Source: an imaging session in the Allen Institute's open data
# Excitatory cells at the top of visual cortex that fire where nothing is shown

A high-contrast drifting grating is the standard way to excite primary visual cortex. In this mouse it mostly did the reverse. The excitatory neurons recorded near the top of layer 2/3 were, taken together, six times more active on a blank grey screen than during gratings. Most of the busiest had receptive fields turned inside out: each fired on and off until a pattern appeared at one place in the visual field, and then it stopped. That place was the same one that excited its neighbours.

These cells behaved as though two influences met in them. One accompanied movement and raised their firing, in some cells most during a fidget and in others most during a sprint. The other came from local visual contrast and shut them off within about a tenth of a second. Among them, and more plentiful a little deeper, were conventional neurons that answered only a few gratings each.

## The circuit and the experiment

Layer 2/3 pyramidal cells receive visual input from layer 4, along with feedback from other cortical areas and neuromodulators that track the animal's state. They excite one another and share a dense network of inhibitory interneurons. A stimulus therefore brings each cell both excitation and inhibition, and the balance decides what is passed on to higher areas.

The animal was a 16-week-old male expressing the calcium indicator GCaMP6f in excitatory cells of the Cux2 lineage, which populates the upper cortical layers. It was head-fixed on a running disc and had no task. Four sites in primary visual cortex, each 400 µm across, were imaged together about 9.5 times a second for 68 minutes. Each site had an upper plane at 130–140 µm and a deeper plane at 250–260 µm. There were 192 distinct cells with clear calcium transients, 80 upper and 112 deeper, a small and active sample of the neurons present. "Activity" here means firing inferred from those transients.

For ten minutes, small grating patches appeared for a quarter of a second each at 81 screen positions. After a ten-second pause came 1,500 large gratings at 80% contrast, each lasting one second and followed by 1.25 seconds of blank screen, taken here to be the usual grey. They combined four orientations, each drifting one way, with five spatial and five temporal frequencies, making 100 different gratings. The session ended with a minute without stimuli. All measurements below come from this one session.

## 1. Gratings lower activity, most of all near the surface

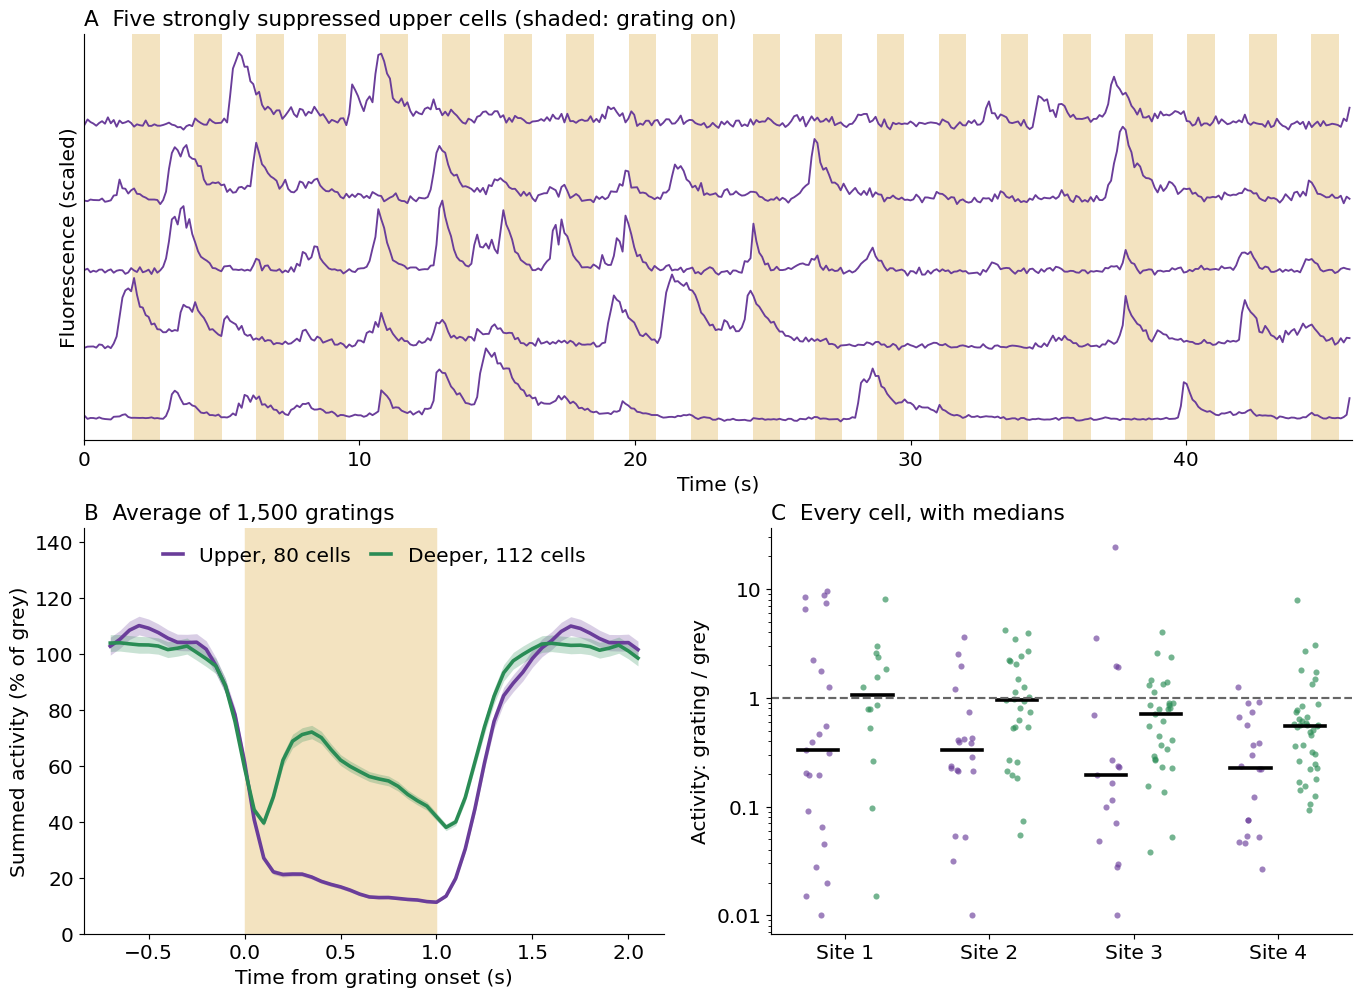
During gratings, the summed activity of upper cells fell to 16% of its level on grey. That of deeper cells fell to 59%. The difference held at all four sites, with upper planes at 11–27% and deeper planes at 43–83%. Averaged over all gratings, 55 of the 80 upper cells were significantly suppressed and 14 were excited. Among the 112 deeper cells, 53 were suppressed and 22 excited. The median cell kept 24% of its activity in the upper planes and 63% in the deeper ones, though this gap narrows greatly if barely active cells are counted too.

Both depths dropped together at grating onset. The deeper population then recovered in part, peaking about 0.3 seconds later, while the upper population stayed down. Activity was halfway back about a quarter of a second after the grating ended. (The slight lead of the fall in the figure probably comes from inferring firing from slow calcium signals. Fluorescence itself turns down at onset.)

A clock error of one second would produce much the same picture, but the timing is sound. Activity began to distinguish one grating from another at the recorded onset, and this signal collapsed at the recorded offset. Nor is the fall a mere dimming of the image. Cells stopped producing new transients: in the upper planes, large rises in fluorescence were eleven times rarer during gratings than during grey.

Some depth dependence is known. In anaesthetised mice, the share of cells that respond to gratings nearly doubles from layer 2 to layer 4 (O'Herron et al., 2020). Here the difference had two sources. Upper cells averaged 2.2 times the activity of deeper cells on grey, but only 0.6 times during gratings. Inhibition probably reaches both depths, finding more ongoing activity to remove above and more visual excitation to offset it below.

## 2. The suppressed cells have receptive fields of silence

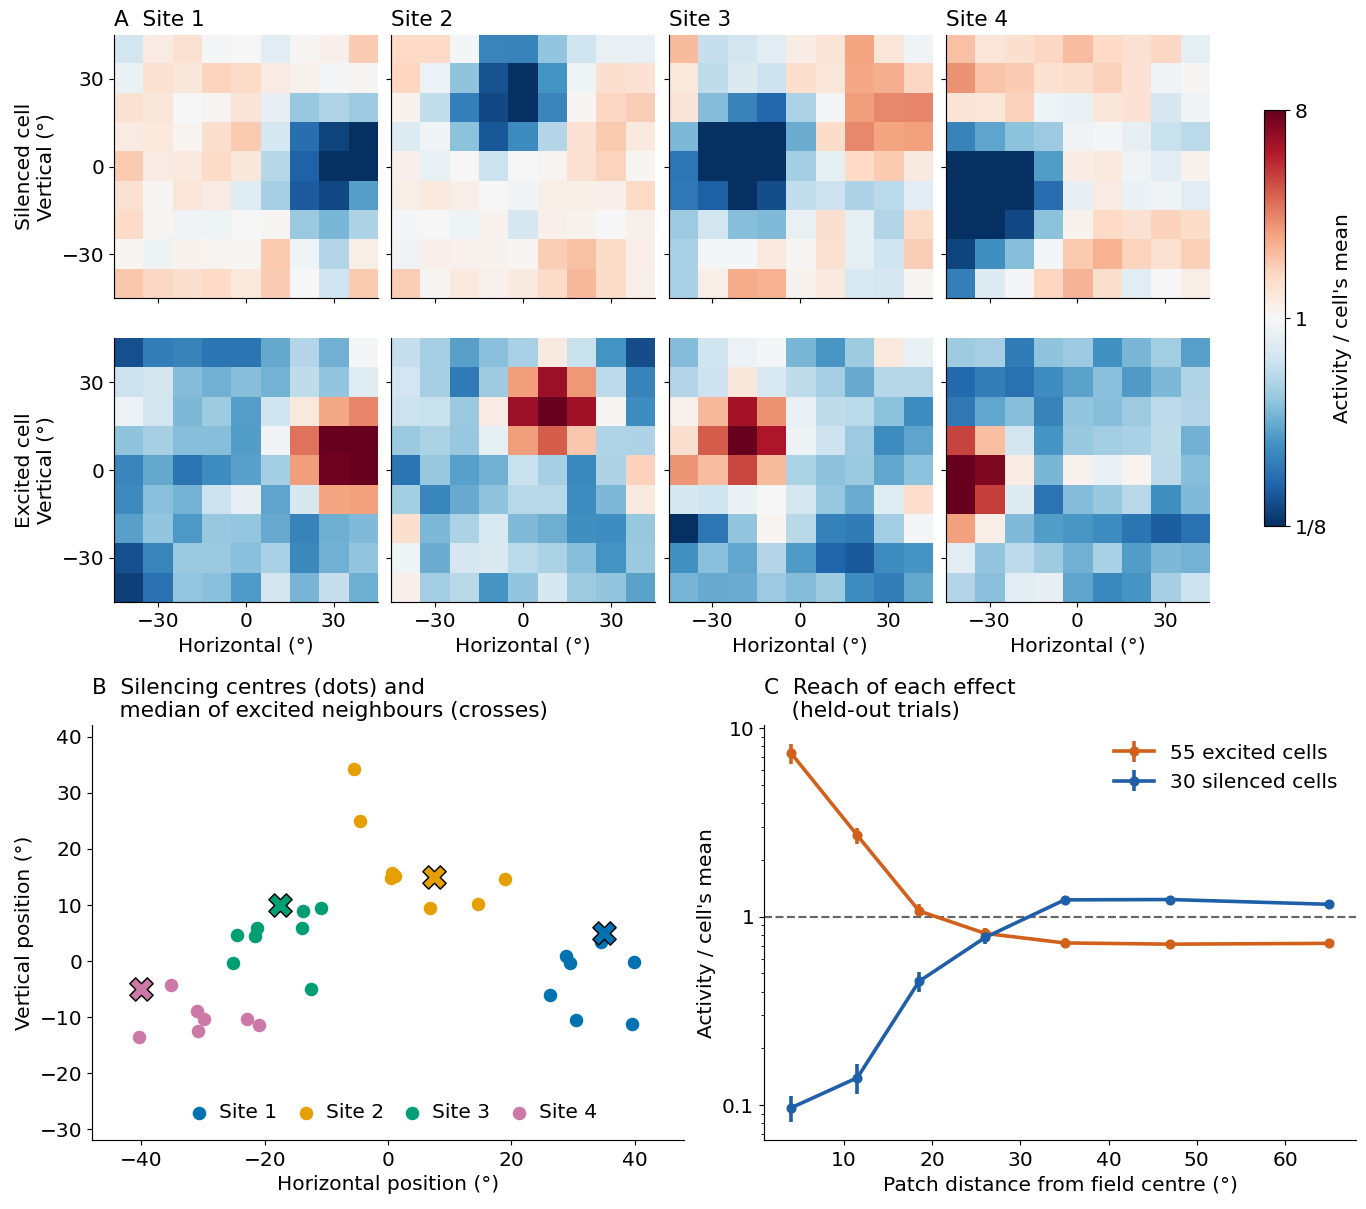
The small patches revealed a receptive field in 85 cells. In 55 of them the dominant effect was the usual excitation. In the other 30 it was a hole in ongoing activity, and these will be called silenced cells. A patch near the centre of the hole cut the median cell's activity to 9% of its level with distant patches, on trials not used to locate the centre. All three patch orientations worked in nearly every cell. Uncorrected fluorescence fell in all 30, and by more than in the surrounding tissue, so background subtraction did not create the holes.

The holes followed the cortical map of visual space. The four sites looked at different parts of the screen, spread over about 75°. In 29 of the 30 cells, the hole lay closer to the excitatory fields of its own site than to those of any other site. The median offset was 9°, against 41° for the other sites. A general startle or change in arousal could not be so specific to place.

The holes were broad. Silencing fell to half strength about 23° from the field centre, compared with about 9° for excitation. But firing cannot drop below zero, which flattens and widens a hole. Measured as fold changes, as in panel C, the two distances were about 16° and 13°, so the underlying inhibition need not reach much farther than excitation.

Silenced cells made up 23 of the 45 upper cells with a receptive field, but only 7 of the 40 deeper ones, although a hole can be seen only in a cell with activity to lose. Those 23 cells produced 68% of the grey-screen activity recorded in the upper planes, so a busy minority explains much of the first finding. Without the silenced cells, gratings left upper activity at 39% and deeper activity at 65%.

The sign of a cell's field predicted its response to the large gratings shown later. The median silenced cell kept 6% of its activity, and the median patch-excited cell kept 79%. For 25 of the 30 silenced cells, even their best grating left them below their grey-screen level.

This differs from classical surround suppression, in which a small stimulus excites a cell and a larger one excites it less. Here the small, centred stimulus was already enough to silence. The probable mechanism is inhibition from interneurons that pool nearby cells of all orientations. Somatostatin interneurons are known to sum input widely and to suppress layer 2/3 pyramidal cells (Adesnik et al., 2012), and parvalbumin interneurons could also do it. Neither was recorded, and a withdrawal of excitation would look the same.

## 3. Firing on grey is more than a rebound

Cells released from inhibition can fire a rebound burst, and the grey intervals were short enough to consist of little else. The final minute argues against this. The mouse had long been motionless, and the upper population ran at only a third of its average grey-screen activity. But that was 105% of its level in the short grey intervals of comparable late rests, and 2.2 times its level during the gratings in those rests. The median silenced cell ran at 84% of its short-interval level.

The patch sequence points the same way. While the mouse ran and patches fell far from their fields, silenced cells were about as active as in the grey intervals during running, with a median ratio of 1.2. They did not need a large grating to end in order to fire.

Their activity came as intermittent bursts. A silenced cell produced a large calcium rise in about 7% of grey intervals, against 0.2% of gratings. These cells probably sit near threshold under a standing excitatory drive, which a visual pattern interrupts.

## 4. Movement raises that drive, and cells prefer different speeds

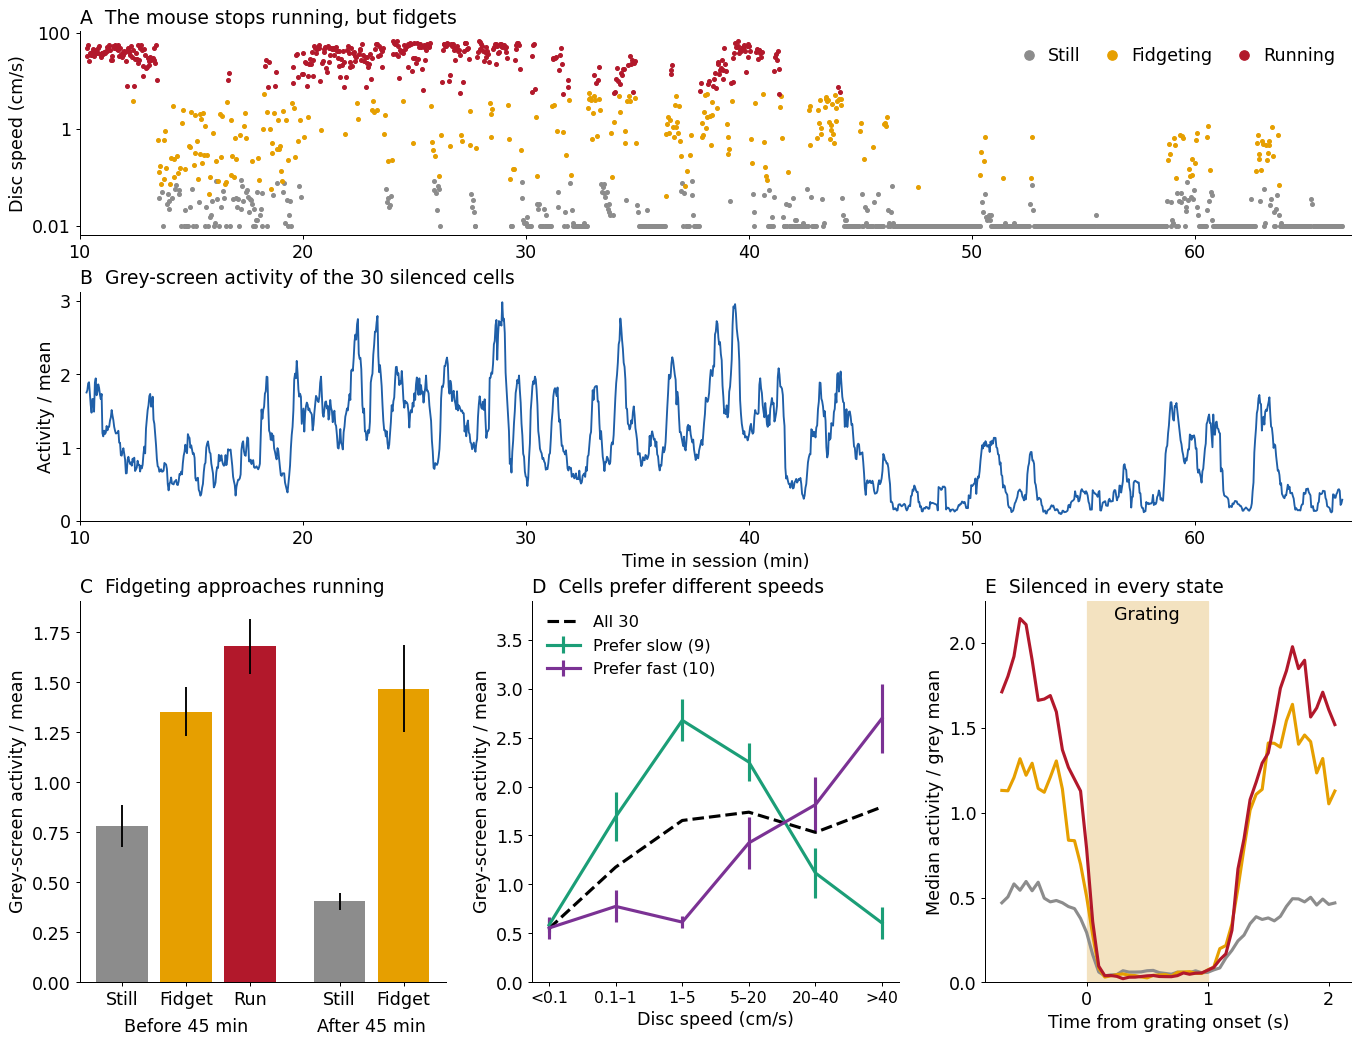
The mouse ran during 398 grating trials, at a median of 37 cm/s. It was still during 818. In the remaining 284 it fidgeted, moving the disc at a median of less than 1 cm/s. On grey, the median silenced cell was about three times more active during running than during stillness, and 24 of the 30 increased. The other cells showed no such rise. Some of this contrast may reflect selection, because the holes were mapped while the mouse was mostly running.

As a group, silenced cells fired at about 1.7 times their average whether the disc moved at 1–5 cm/s or above 40 cm/s. But this flat average hid opposite preferences. Ten cells were at least twice as active at the high speed, and nine were at least twice as active at the low one, where chance would give about four such cells in all. The cells ranked in much the same order during the separate patch sequence (correlation 0.7). Speed thus changed which cells fired more than it changed their total.

After 45 minutes the mouse ran no more, and during stillness these cells sank to 0.4 of their average. That could have been bleaching or fatigue. But in a few late bouts, about 50 trials in all, the animal fidgeted at only about 0.5 cm/s. Activity returned to 1.5 times average, close to that in earlier running, and 26 of the 30 cells took part. It outlasted two of these bouts by tens of seconds but fell promptly after others. Movement of the image is an unlikely cause, since gratings abolished the effect.

Gratings pushed the median cell to nearly the same floor in every state, about 5% of its average grey-screen activity. State therefore set how much activity there was to remove. Summed upper activity during gratings was 13% of the grey level in running and 28% in stillness.

A rise with slight movement looks like arousal. Cholinergic axons in visual cortex are known to signal locomotion in a largely on-or-off way (Yogesh and Keller, 2024), which makes acetylcholine one candidate. An on-or-off signal alone could not give cells opposite speed preferences, however, so graded inputs related to movement or arousal probably contribute. Both are guesses, and no pupil measurement was available to test them.

Vision also acted on behaviour. When running, the mouse slowed from about 39 to 32 cm/s during each grating, on average, and sped up again on grey. The finest gratings caused no slowing. Braking cannot explain the silencing, which also occurred with those gratings and when the mouse was still.

## 5. Other cells are sharply selective and carry the grating's identity

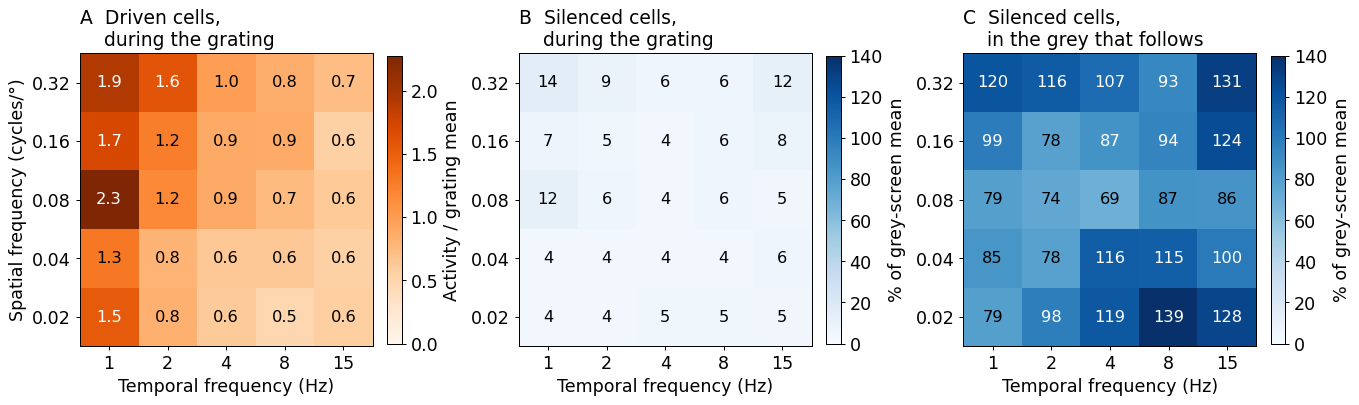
Seventy-five cells were driven by gratings, meaning that they were reliably tuned and that their best grating at least doubled their activity. They made up between a quarter and a third of upper cells and nearly half of deeper cells. Very few were also silenced cells. The median driven cell exceeded half its peak response for just 3 of the 100 gratings, and its best grating raised activity twelvefold over grey on independent trials. Preferences covered all orientations and spatial frequencies, but 48 of the 75 cells favoured the lowest temporal frequency, 1 Hz.

These cells were suppressed too. The less effective half of the gratings pushed 66 of the 75 below their grey-screen level, typically to about half of it. Narrow excitation thus seems to stand on broad suppression in driven cells, whereas silenced cells show the suppression nearly alone. In the median silenced cell, every combination of spatial and temporal frequency left only 4–14% of grey-screen activity.

The two groups accordingly told different things. From a single held-out trial, the driven cells identified orientation 72% of the time, where chance is 25%. They identified the exact grating 26% of the time, where chance is 1%. The 30 silenced cells managed only 29% for orientation, against 55% for an equal number of driven cells. They did tell grating from grey, 95% of the time in running and 72% in stillness. Silenced cells mainly report that a pattern is present, and driven cells report what it is.

Driven responses roughly doubled with running, in line with the familiar gain effect. They were strongest in the first third of the gratings, when the mouse ran most, and did not decline steadily thereafter. They were not measurably weaker when the previous grating had the same orientation or spatial frequency.

## 6. Recovery depends on the grating that has just ended

Although all gratings nearly abolished firing in the silenced cells, they left different aftermaths (panel C above). After gratings of middling stripe width, 0.08 cycles per degree, activity in the following grey reached only 79% of average. After the coarsest and finest gratings it reached 113% and 114%. This dip appeared in 27 of the 30 cells, was also present in the still mouse, and had largely gone one trial later. Orientation made no difference.

Drift rate mattered for coarse gratings. Recovery reached 121% after fast ones and 85% after slow ones, although only 20 of the 30 cells agreed on this. So the firing on grey is not wholly independent of what came before, and a true offset response may add to it after fast motion.

One possible explanation is that middling gratings recruit the most inhibition. The excess would be invisible while the cells are already silent, and would show only as a weaker recovery. Adaptation of their excitatory inputs would fit equally well.

## 7. The silenced cells are switched off together but burst separately

A shared drive might make these cells fire as one assembly, but it did not. Their grey-screen activity had a mean pairwise correlation of about 0.15 within a plane, and only 0.08 with stimulus, movement and slow trends accounted for. That remainder was 0.04 between the two depths of a site and 0.03 between sites. Within a plane, close pairs were no more alike than pairs over 200 µm apart, though there were only 60 pairs to compare.

Driven cells showed little clustering either. The correlation between their tuning profiles was 0.11 within 100 µm, 0.07 farther apart, and 0.06 between sites. Neighbours in this tissue mainly share a location in visual space. Common inputs probably set when a silenced cell may fire, while its own particular inputs decide when it does.

## What the cells might be for

Neurons suppressed by all high-contrast patterns have long been known, but as a small minority of about 1–5%. In mouse visual cortex the behaviour is common among VIP interneurons, and it was rare among Cux2 cells in an earlier study (Millman et al., 2020). Here, 30 of 192 active cells, identified as excitatory by the mouse line alone, had a silencing field. The figures are not directly comparable, because the criteria differ and counting only active cells favours those with activity to lose. The same study found that many layer 2/3 pyramidal cells prefer low contrast. The silenced cells might be such cells, tuned to faint patterns that this session did not include.

Another possibility is that they signal missing visual motion. Some layer 2/3 neurons are known to combine movement-related excitation with visually driven inhibition, so that they fire when the animal moves and the scene does not (Jordan and Keller, 2020). The silenced cells seem to have both ingredients, and a third of them fired much more in fast running, as a prediction of visual flow should. Nearly as many preferred slow movement, which fits less well. The disc also never controlled the screen, so no prediction was tested. A cortical model produces visually suppressed layer 2/3 cells through recurrent inhibition, without any predictive input (Galván Fraile et al., 2024).

What this one mouse shows is more limited. Near the top of its visual cortex, much of the recorded activity came from cells that fired when the animal was active and their part of the screen was empty. A stimulus was marked there by a few selective cells switching on and by their busy neighbours falling silent.

